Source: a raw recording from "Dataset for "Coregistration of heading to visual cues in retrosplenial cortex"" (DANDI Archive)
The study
Awake mice are head-fixed under a two-photon microscope in a round, air-floated chamber with visual cues on its wall. Local excitatory neurons, or incoming axons in other recordings, are imaged in posterior dysgranular retrosplenial cortex to ask how heading and visual landmarks are related there.

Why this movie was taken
It is one of many recordings in which a motor turns the chamber wall and floor around the mouse; the clip was not chosen for its content. Female SKKS125 (TITL-GCaMP6s, Slc17a7-Cre) expresses GCaMP6s in excitatory neurons; brightening reports calcium rises from firing. One greyscale panel, 1.63 µm per pixel, about 780 µm across. The 150 frames cover 0 to 59.6 s, about 0.4 s apart (timed at 10 raw frames/s as in the paper; the file states about 20). The clip lies in the first rotation block, lit according to the protocol. Heading starts at 263 degrees and advances about 21 degrees/s; full turns end at 17.1, 34.1 and 52.1 s. Cue positions are not recorded. Four raw frames are averaged per frame, with rigid sideways motion correction, light smoothing and fixed contrast; focus shifts remain, bleaching is uncorrected, and orientation may be rotated or mirrored.

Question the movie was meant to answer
Does the fluorescence of individual neurons change during chamber rotation, and does any change bear a relation to heading across successive turns?

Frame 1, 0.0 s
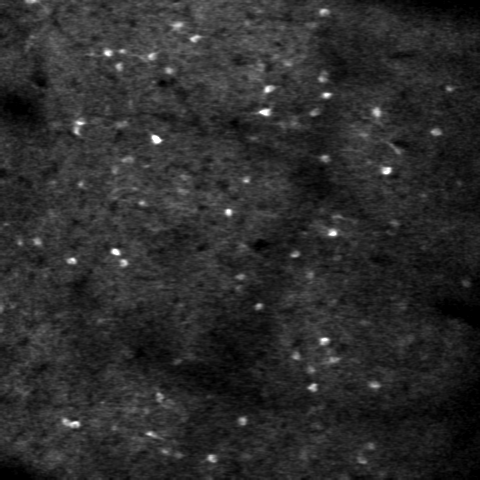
Excitatory neurons of the posterior retrosplenial cortex sit here among the axons and dendrites that connect them. This area is known to combine visual landmark input with head-direction signals from the anterior thalamus and related regions. When a neuron fires, calcium enters through voltage-gated channels and binds GCaMP6s, so its cell body brightens within a fraction of a second and fades over a second or more. At 21 degrees/s, that slow decay would smear even a sharply tuned response over tens of degrees.

The mouse's head stays fixed while the wall and floor turn, so landmarks sweep past without the vestibular signals of a real head turn. A neuron driven by a particular view should therefore brighten once or more per turn, at matching headings; arousal or movement need not repeat that way.

At the starting heading of 263 degrees, a few dozen cell bodies stand out, some with short dendrites, against dim neuropil and dark patches that are probably blood vessels. The brightest, a tapered cell near the centre of the close-up, may be firing, or may simply have high resting calcium or abundant indicator. Many other neurons are probably present but too dim to resolve. One frame cannot separate these possibilities or show tuning.

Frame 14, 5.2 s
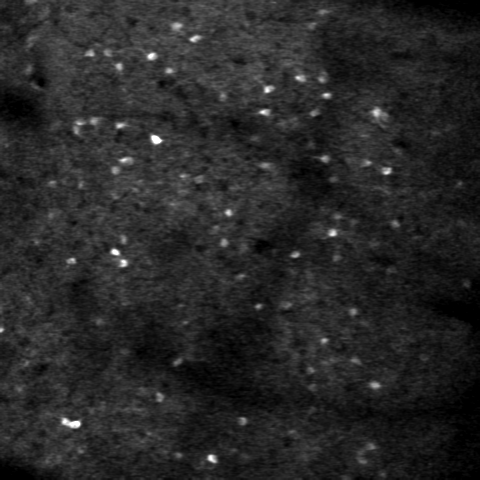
Different neurons are active at different moments as the heading advances from 263 to about 12 degrees. Near the brightest tapered cell, two neighbours are brighter by about 1.6 s, near 297 degrees, and the more elongated one then fades partly. By 3.6 to 4.4 s, around 340 to 355 degrees, other cell bodies have emerged from the background, including one just beside a dark vessel-like patch. Meanwhile several cells bright at the start dim over seconds, as expected when firing stops and calcium is pumped out and leaves GCaMP6s.

Because unchanged neurons lie beside changing ones, a focus shift probably does not explain most of this, though it could alter individual faint cells. The tapered cell stays bright throughout, which favours high resting fluorescence or sustained firing over one brief event.

This staggered recruitment would fit neurons preferring different views or headings, but with less than a third of a turn, movement, arousal or spontaneous firing fits equally well. The test is whether the same cells brighten again near the same headings, about 17 s later.

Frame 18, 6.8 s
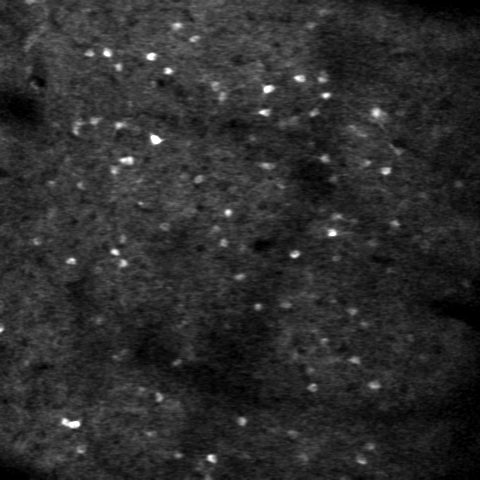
More neurons are recruited than fall silent as the heading advances from about 12 to 46 degrees. The clearest riser is one of a close pair of cell bodies up and to the left of the tapered cell. It is dim as the interval opens, brightens by 6.0 s, near 29 degrees, and stays bright, while its partner hardly changes. A rise over under a second fits a burst of spikes loading GCaMP6s with calcium; the plateau could reflect continued firing or slow indicator decay. The partner's steadiness argues against a shared focus shift or a signal reaching both cells equally.

This is a second bout, because the same cell was bright at 0 s, near 263 degrees, and faded over the next few seconds. Two bouts over 120 degrees apart within one turn already count against one narrow preferred direction.

A second neuron nearby brightens more gradually, while another, beyond them, dims, as its calcium probably clears. The tapered cell remains near display saturation, so modest changes in its firing could be hidden.

The riser is still worth checking near 29 degrees on the next turn, around 23 s; one response cannot establish tuning.

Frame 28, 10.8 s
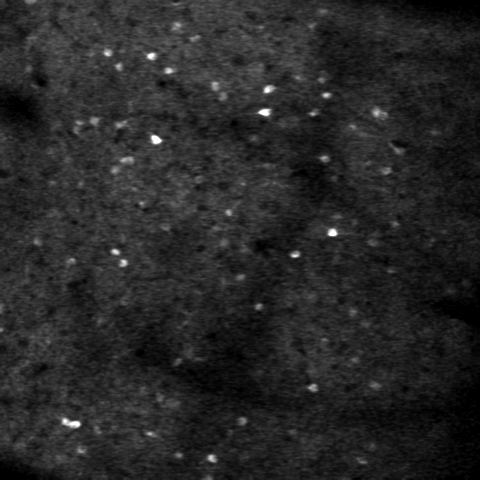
Between about 46 and 130 degrees of heading, more neurons lose calcium than gain it, so the visibly active group thins. A cell up and to the right of the tapered neuron fades stepwise from 6.8 to 8.8 s and is barely visible by 10.8 s, as expected when firing stops and GCaMP6s slowly releases calcium. An elongated cell just below and left of the tapered neuron falls faster, mostly by 7.6 s. In the close pair farther up and left, one member has nearly faded by 10.8 s while its partner stays bright.

Against this trend, another cell right of the tapered neuron brightens by about 7.6 to 8 s, near 63 to 71 degrees, and stays bright, probably through continued firing. A dimmer cell between them rises later, near 10 s.

These opposing changes argue against bleaching or a uniform loss of activity, though a slight focus shift could hide some faint cells. Sequential view tuning or a fall in arousal-linked firing could both contribute; the riser should be checked near 25 s.

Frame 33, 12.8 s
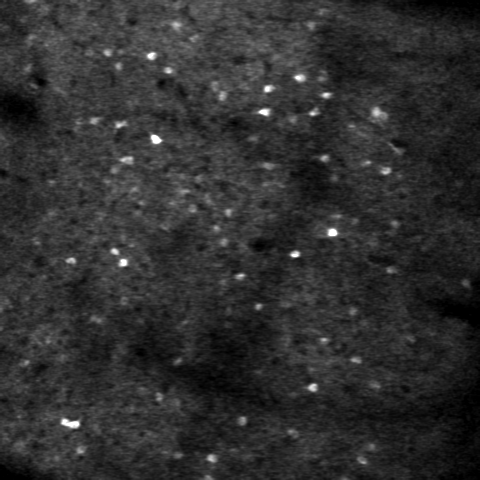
Another subset of neurons starts firing as the heading moves from about 130 to 173 degrees, so the thinning described earlier does not continue. The clearest riser, up and to the right of the tapered neuron, goes from barely visible at 11.2 s to distinct at 11.6 s, near 148 degrees. It is still bright at 12.8 s, consistent with a burst loading GCaMP6s, then further firing or slow decay. It is the same cell that faded between 6.8 and 8.8 s, so it has fired at two headings in one turn, which weakens a single-direction explanation.

In a touching pair, also up and to the right of the tapered neuron, the upper cell, which had risen near 10 s, dims while the lower one stays bright or brightens, so their relative brightness has reversed by 12.4 s. Such opposite changes in adjacent cells point to separate calcium signals, probably from different inputs. Other faint risers are less secure, because the neuropil as a whole brightens by about a fifth at 12.8 s, although the background pattern gives no sign of a change in depth.

The abrupt riser should be checked near 28.7 s.

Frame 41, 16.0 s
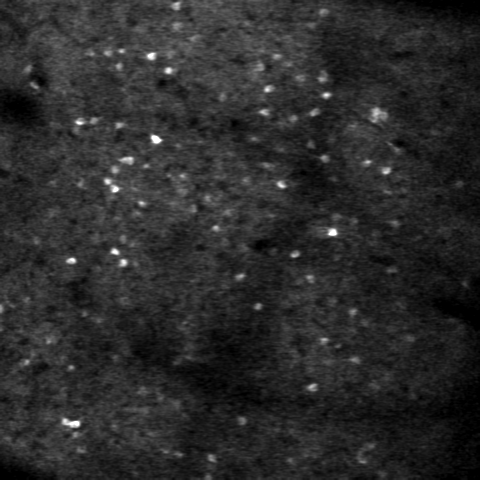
Firing passes to another subset of neurons as the heading advances from about 173 to 239 degrees. Below and left of the tapered neuron, two adjacent cells, neither distinct at 12.8 s, light up in sequence: one by 14.4 s, near 206 degrees, and its neighbour between 14.8 and 15.6 s, near 214 to 231 degrees. Such staggered onsets suggest separate spike bursts rather than a focus shift or one cell's signal spreading into the other. Farther right, another neuron builds up from 13.2 to 14.4 s and stays bright, as repeated firing could load GCaMP6s faster than it releases calcium.

Meanwhile, two cells up and to the right of the tapered neuron dim over seconds, the farther one mostly by 14.8 s and the nearer by 16.0 s, probably as firing slows.

The first turn is not quite complete, so sequential view tuning and spontaneous or movement-linked firing remain open; the adjacent pair should be checked near 31.5 and 32.5 s.

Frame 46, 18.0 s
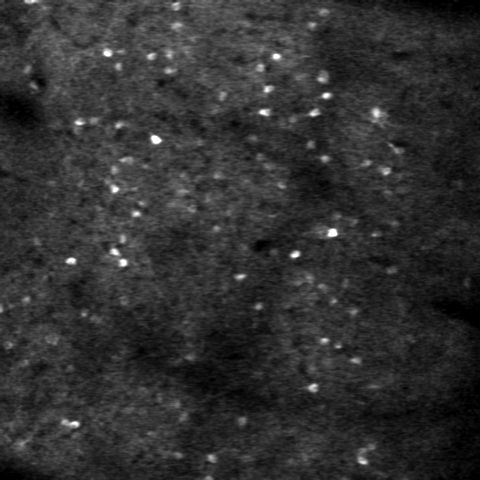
As the first turn ends at 17.1 s, active neurons still replace one another rather than falling silent together. Between headings of about 239 and 256 degrees, calcium falls in the elongated neuron just below and left of the tapered cell, in the upper member of the close pair beneath it, and in a neuron farther right. All three are dim by about 16.8 s, probably because firing has slowed, whereas the pair's lower member stays bright.

Far up and left, another cell brightens from about 16.8 s and stays bright. At 18.0 s, near 282 degrees, a cell below the close pair appears abruptly, which fits a new spike burst. Some other cells dim around 16.8 to 17.6 s and recover together, so a brief focus shift may contribute to the late rises. It would not explain the three faders, which remain dim at 18.0 s.

One turn shows changing activity but not repetition. The first heading-matched test of the elongated neuron comes near 18.7 s, at about 297 degrees.

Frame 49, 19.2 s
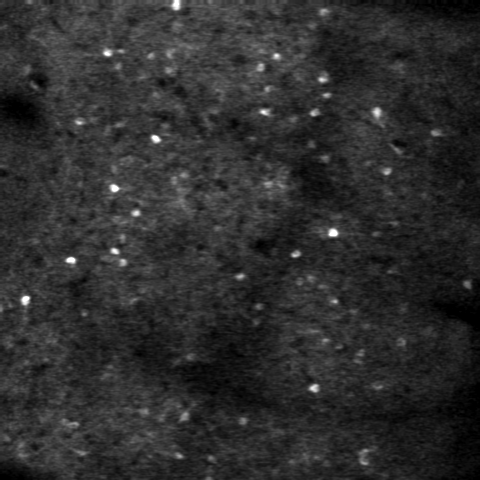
The imaged depth probably begins to change here, so a loss of signal no longer means that a neuron has fallen silent. Dark spots and neuropil kept one pattern through the first turn, but between 18.0 and 19.2 s that pattern starts to change, a cell far to the right gains a visible process, and more cells dim than brighten. An adjacent pair near the lower left corner loses about a third of its signal in 0.4 s, at or beyond the fast end of GCaMP6s decay in other cortical neurons (PMC4177405).

One response is harder to explain by depth alone. A neuron far to the left of the field, faint at 18.0 s, is bright by 18.4 s, near 291 degrees, and stays so, as expected from a burst loading GCaMP6s. Steady neurons such as the close pair's lower member show that not everything moves together.

The elongated neuron just below and left of the tapered cell does not repeat its first-turn rise. As heading passes 297 degrees near 18.7 s it fades further, and it is almost lost in the neuropil by 19.2 s. Because the plane is moving, this missing repeat is only weak evidence against tuning to that view.

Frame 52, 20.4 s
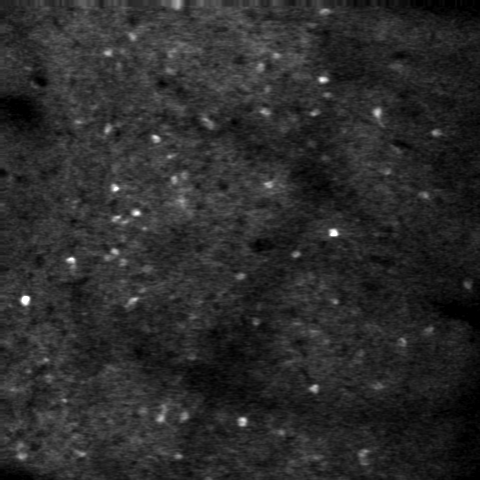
The brain has probably shifted in depth beneath the microscope as heading advances from about 307 to 332 degrees, perhaps as the mouse moved or braced. Dark vessel-like patches change outline, one neuron near the left edge loses its visible process while a neighbour gains one, and many scattered cells dim as new elongated ones emerge in steps from 19.6 s. A shared fall in firing would not reshape vessels, so most of this turnover cannot be read as a population switch.

Some neurons may still have fired. A round cell low in the field, dim at 19.2 s, is bright by 20.0 s, near 327 degrees, without changing shape or place. That fits GCaMP6s loading with calcium, though a centred focus could contribute. An adjacent pair on the left, below two bright cells, emerges from 20.0 s but is less secure.

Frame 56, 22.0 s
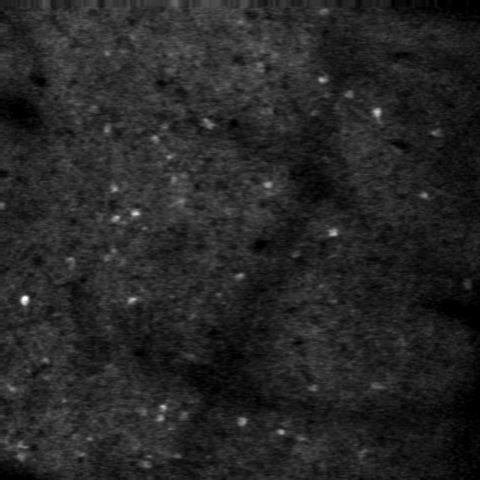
Most of the visible neurons lose signal together as the heading advances from about 332 to 6 degrees. In a group on the left, several bright cell bodies fade step by step over 1.6 s, a speed that fits calcium leaving GCaMP6s after firing slows. A shared burst around 20 s, perhaps driven by movement or arousal, could leave such a decay. However, neuropil dims slightly too and one neuron's process shrinks from view, so continuing depth drift probably contributes; the larger dark patches change less than before.

A few cells depart from the trend. The brightest cell near the left edge barely changes, though saturation could hide a fall. A cell low in the field brightens by 21.2 s, near 349 degrees, and another at upper right emerges then and persists. Both are candidate responses, with focus a rival cause.

The headings where cells emerged at 3.6 to 4.4 s have now passed again without a clear group recurrence, but drift makes this weak evidence against tuning.

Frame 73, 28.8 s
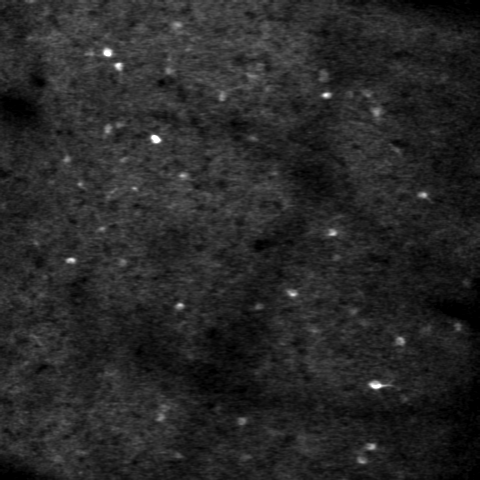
Several neurons probably fire in separate bursts as heading advances from about 6 to 150 degrees, after the shared fade bottoms out between 24.4 and 24.8 s. The bright cell near the left edge halves in about 1.6 s and is lost by 25.6 s, a decay that GCaMP6s clearance would give, so its earlier steadiness did not mean lasting activity.

The tapered cell left of centre, saturated through the first turn, has sunk to about a quarter of that and recovers between 24.8 and 25.6 s. Other cells return or vanish over the same step, so a shared burst or a small depth change could contribute.

Later rises are more convincing. Two adjacent neurons at upper left climb by 27.6 s and further by 28.8 s, near 150 degrees. At lower right, a neuron and its process brighten mainly after 27.6 s, as calcium probably rises in both, though its sharper outline allows refocusing.

The left member of the upper-left pair is the cell that rose at 6.0 s near 29 degrees. It stays at its dimmest near 23 s, when that heading returns, and rises about 90 degrees later. The cells to be checked near 25 and 28.7 s stay dim too, but the plane has not returned to its first-turn depth. The upper-left pair should be checked around 45 to 46 s.

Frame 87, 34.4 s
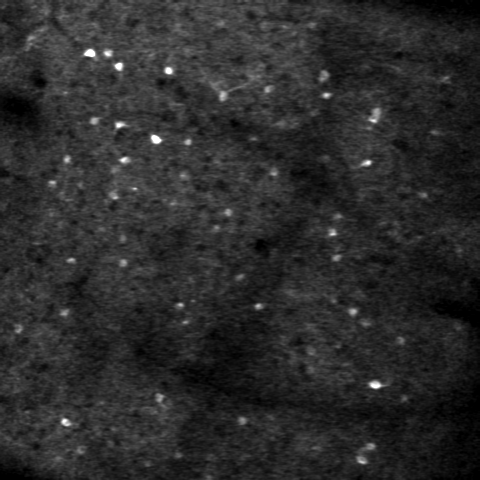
Many visible neurons lose and then regain calcium signal as the heading advances from about 150 to 269 degrees, completing the second turn. The intensely bright cell left of centre fades by 30.8 s and recovers by 33.6 s, as a pause and renewed firing would produce. The background pattern also shifts abruptly from 30.0 to 31.2 s, outlines soften and processes fade, so a second, briefer depth excursion probably causes much of the dip.

A neuron at upper right peaks from 30.4 to 30.8 s, near 195 degrees, while most dim. It brightens and falls with that excursion, so it may simply have come into focus. A firmer response follows once the plane has settled: beside the upper-left pair, a third cell appears by 32.4 s and is near saturation by 33.2 s, around 250 degrees, while its nearest neighbour changes little, suggesting its own burst.

More cells and brighter neuropil at 34.4 s would fit arousal, returning focus or both. The adjacent pair due near 31.5 to 32.5 s shows no clear repeat, but focus makes that weak evidence.

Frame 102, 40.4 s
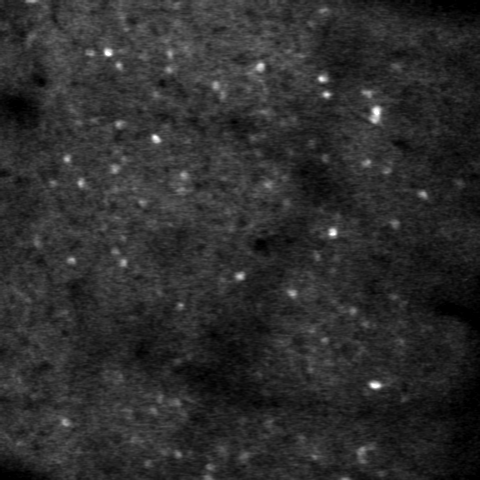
Neurons again switch activity cell by cell as heading advances from about 269 to 40 degrees. Up and right of the intensely bright cell left of centre, one neuron appears by 36.4 s, near 313 degrees, and is brightest at 38.4 s, near 357 degrees. The dendrite-bearing neuron touching it changes less, suggesting a separate spike burst. It dips at 37.6 s as its neighbour's dendrites fade, which is probably a brief focus change. In the first turn this neuron rose near 10 to 11 s, between about 115 and 140 degrees, so its firing does not keep to one heading.

Below and left of the bright cell, an elongated neuron declines over about 2 s, as calcium leaving GCaMP6s would produce, while the cell beside it brightens and another farther left rises by 37.6 s and persists.

After 39.2 s many cells dim, and dendrites vanish while outlines soften, so depth drift probably accounts for much of this.

Several cells emerge near 336 to 353 degrees, roughly as in turn one, but turn two lacked a clear match, so tuning is unproven.

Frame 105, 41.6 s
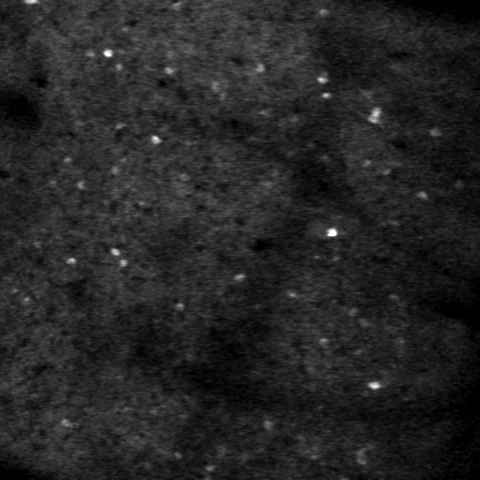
One neuron probably fires a burst during a largely shared loss of signal, as heading advances from about 40 to 65 degrees. In the close pair toward the lower left, the upper cell is faint at 40.4 s, jumps in brightness by 40.8 s, near 48 degrees, and stays well above its starting level, while its neighbour hardly changes. This contrast suggests calcium entry in that cell alone, though a small depth difference between the two could mimic it. The same cell was bright for most of the first turn, so its signal is not confined to this heading.

Elsewhere many neurons dim. Several scattered through the upper left fade step by step, most losing a quarter to a half of their signal in this interval, a pace that calcium clearance could explain. Small dark spots sharpen and fine processes appear beside the bright pair at upper right, so a modest depth change probably adds to the loss, and these fades are poor evidence of silencing. Another cell toward the upper right fades gradually over 1.2 s.

The abrupt riser can be checked near the same heading at about 58.6 s.

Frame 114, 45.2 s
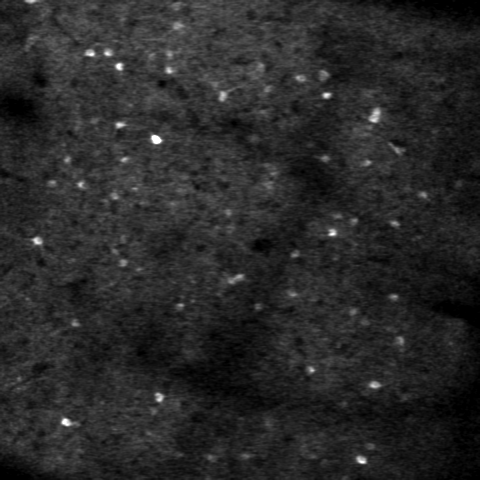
Several neurons load calcium separately as heading advances from about 65 to 142 degrees, while one earlier burst decays. In the close pair toward the lower left, the upper cell that jumped at 40.8 s fades over about 2 s, and its neighbour fades less, which fits GCaMP6s releasing calcium after brief firing.

Between 42.8 and 43.2 s, near 100 degrees, the bright neuron left of centre intensifies and stays saturated. It is the cell that recovered at 25.2 s, about 25 degrees earlier in the turn, but it was saturated through all headings of the first turn and recovered by 33.6 s near 250 degrees. Its dips and recoveries run with those of most other cells, so focus or arousal explains them at least as well as heading.

In the upper-left group, the leftmost cell and the one below climb by 44.8 s, near the heading flagged for recheck, while the already bright cell between them dims. That is only a partial match.

A neuron near the left edge appears abruptly by 45.2 s, probably from a fresh burst.

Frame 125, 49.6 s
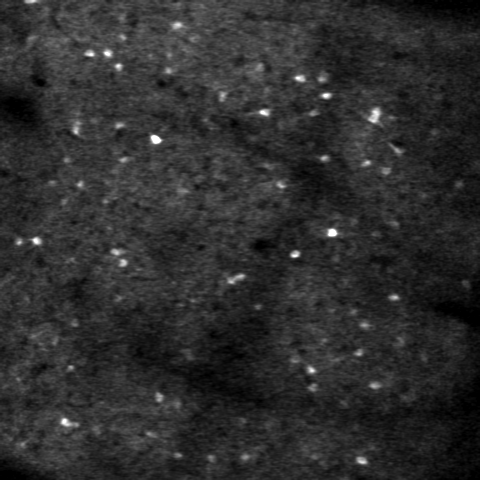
Several neurons regain signal and a few probably start separate bursts as heading advances from about 142 to 215 degrees; the turning slows to about 7 degrees/s between 46.5 and 48.0 s. Up and right of the intensely bright cell, a neuron absent at 45.2 s emerges by 46.0 s and is bright by 46.8 s. It was among the brightest cells of the first turn, and others lost since about 20 s return with it as the background pattern moves back toward its first-turn state. Refocusing is therefore as likely as new firing. Many cells and the neuropil dim near 47.2 s, during the slow-down, and partly recover by 48.0 s.

A neuron right of centre rises from 47.6 to 48.4 s, near 177 to 188 degrees, and is strongest at 49.6 s. It is the cell that built up from 13.2 s, also near 180 degrees. It stayed dark near 30 s, when that heading came round with the plane displaced, so it is a candidate for heading tuning; chance is not excluded.

By 49.6 s, the upper cell of an adjacent pair left of centre has brightened beside a steadier partner. It jumped at 40.8 s, so it has fired at two distant headings.

The intensely bright cell stays saturated past the heading where it faded at 30.8 s, so that fade did not repeat, weakening the case for narrow tuning.

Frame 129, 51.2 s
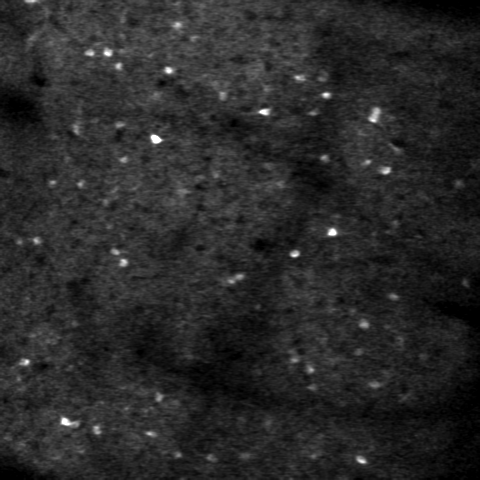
More neurons release calcium than gain it as heading advances from about 215 to 250 degrees, while several widely separated cells begin their own bursts. Near the upper-right pair, a faint cell brightens by 50.0 s and stays bright, whereas one at lower right rises in the same step but fades by 51.2 s, as a shorter burst would.

Around 50.4 s many cells and the neuropil dim briefly, probably from a small depth shift. Afterwards a neuron near the lower left edge appears by 50.8 s, near 241 degrees, and strengthens. Another, right of the bright lower-left cell, becomes distinct only at 51.2 s, and one at upper left climbs over the same frames. Because these rise beyond any shared recovery, firing is likely.

Two neighbours at the left edge fade over about a second, as calcium clearance would produce, although dimming dendrites elsewhere implicate focus too.

The upper-left group shows no clear counterpart to the rise around 250 degrees last turn, a test that drift in depth still limits.

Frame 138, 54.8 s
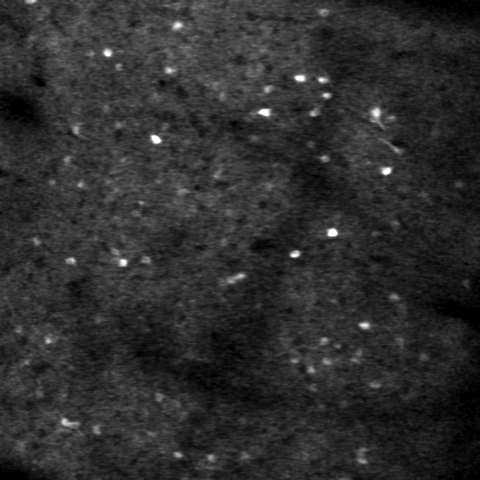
Several neurons fire separate bursts as the third turn ends at 52.1 s and heading moves on to about 326 degrees. A cell between the intensely bright cell and the upper-right pair climbs within about 0.8 s, peaks at 53.6 s, near 300 degrees, and has mostly faded by 54.8 s, while its surroundings hardly change. This fits a brief burst followed by calcium leaving GCaMP6s. Below the upper-right pair, another neuron fades until 53.6 s, then recovers strongly by 54.8 s, probably as firing resumes. One up and left of the pair brightens mainly in the last steps, near 320 degrees.

Depth drift still contributes: the pair's lower member fades as nearby processes sharpen, and a cell at the lower edge dims and loses its compact outline. The rebounds near 54.4 s are therefore less secure than the brief burst.

The intensely bright cell has stayed saturated since 43.2 s, over about 225 degrees, further weakening narrow tuning, although saturation hides modulation.

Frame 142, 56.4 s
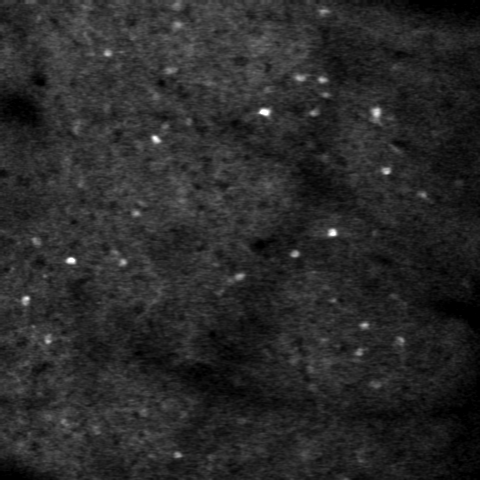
Most visible neurons lose signal together as heading advances from about 326 to 1 degree, while a few load calcium against the trend. The upper-right group, several cells at upper left and much of the lower-right cluster dim over 1.6 s. This would fit calcium clearance after shared firing, but the bright upper-right neuron's process fades from view too, so depth drift probably contributes.

On the left, one neuron brightens by 55.2 s, near 335 degrees, and stays bright while its neighbour to the right fades by 56.0 s, suggesting a separate burst. Two fainter cells emerge by about 55.6 s and persist, and another neuron near the left edge appears abruptly at 56.4 s. Three of these four also brightened together at 18.0 to 18.4 s, between about 283 and 291 degrees, just as the earlier broad loss began. Their joint return 45 degrees or more later in the turn suggests a shared state or a similar depth change rather than a shared preferred heading.

The intensely bright cell dims by 56.4 s with the rest.

A shared fade came near these headings on the second pass, but the first pass, at about 3 to 4.5 s, brought none, so heading alone does not explain it.

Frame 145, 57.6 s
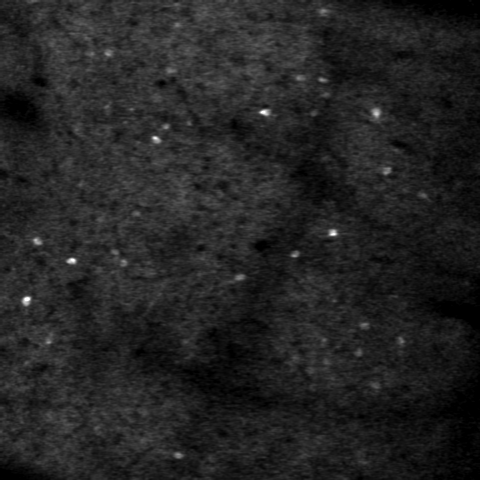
Most visible neurons continue to lose signal as heading advances from about 1 to 27 degrees, while a few near the left edge load calcium. The upper-right group and lower-right cluster dim step by step over 1.2 s, a pace that fits GCaMP6s releasing calcium as firing slows. Small dark spots sharpen while cell outlines shrink, however, so depth drift probably adds to the loss. The brightest cells above centre and to its left also shrink, so even they are not steady.

Against this trend, a neuron near the left edge intensifies by 56.8 s, near 10 degrees, and a fainter cell above it becomes distinct in the same step. Both stay bright while a cell below them fades, favouring new firing, though local tilt of the tissue could contribute.

Broad dimming has now spanned headings near 0 to 30 degrees on three successive passes, though it began at different points each time and was absent on the first pass. Turn-linked movement of the brain could contribute, but so few passes cannot separate it from chance.

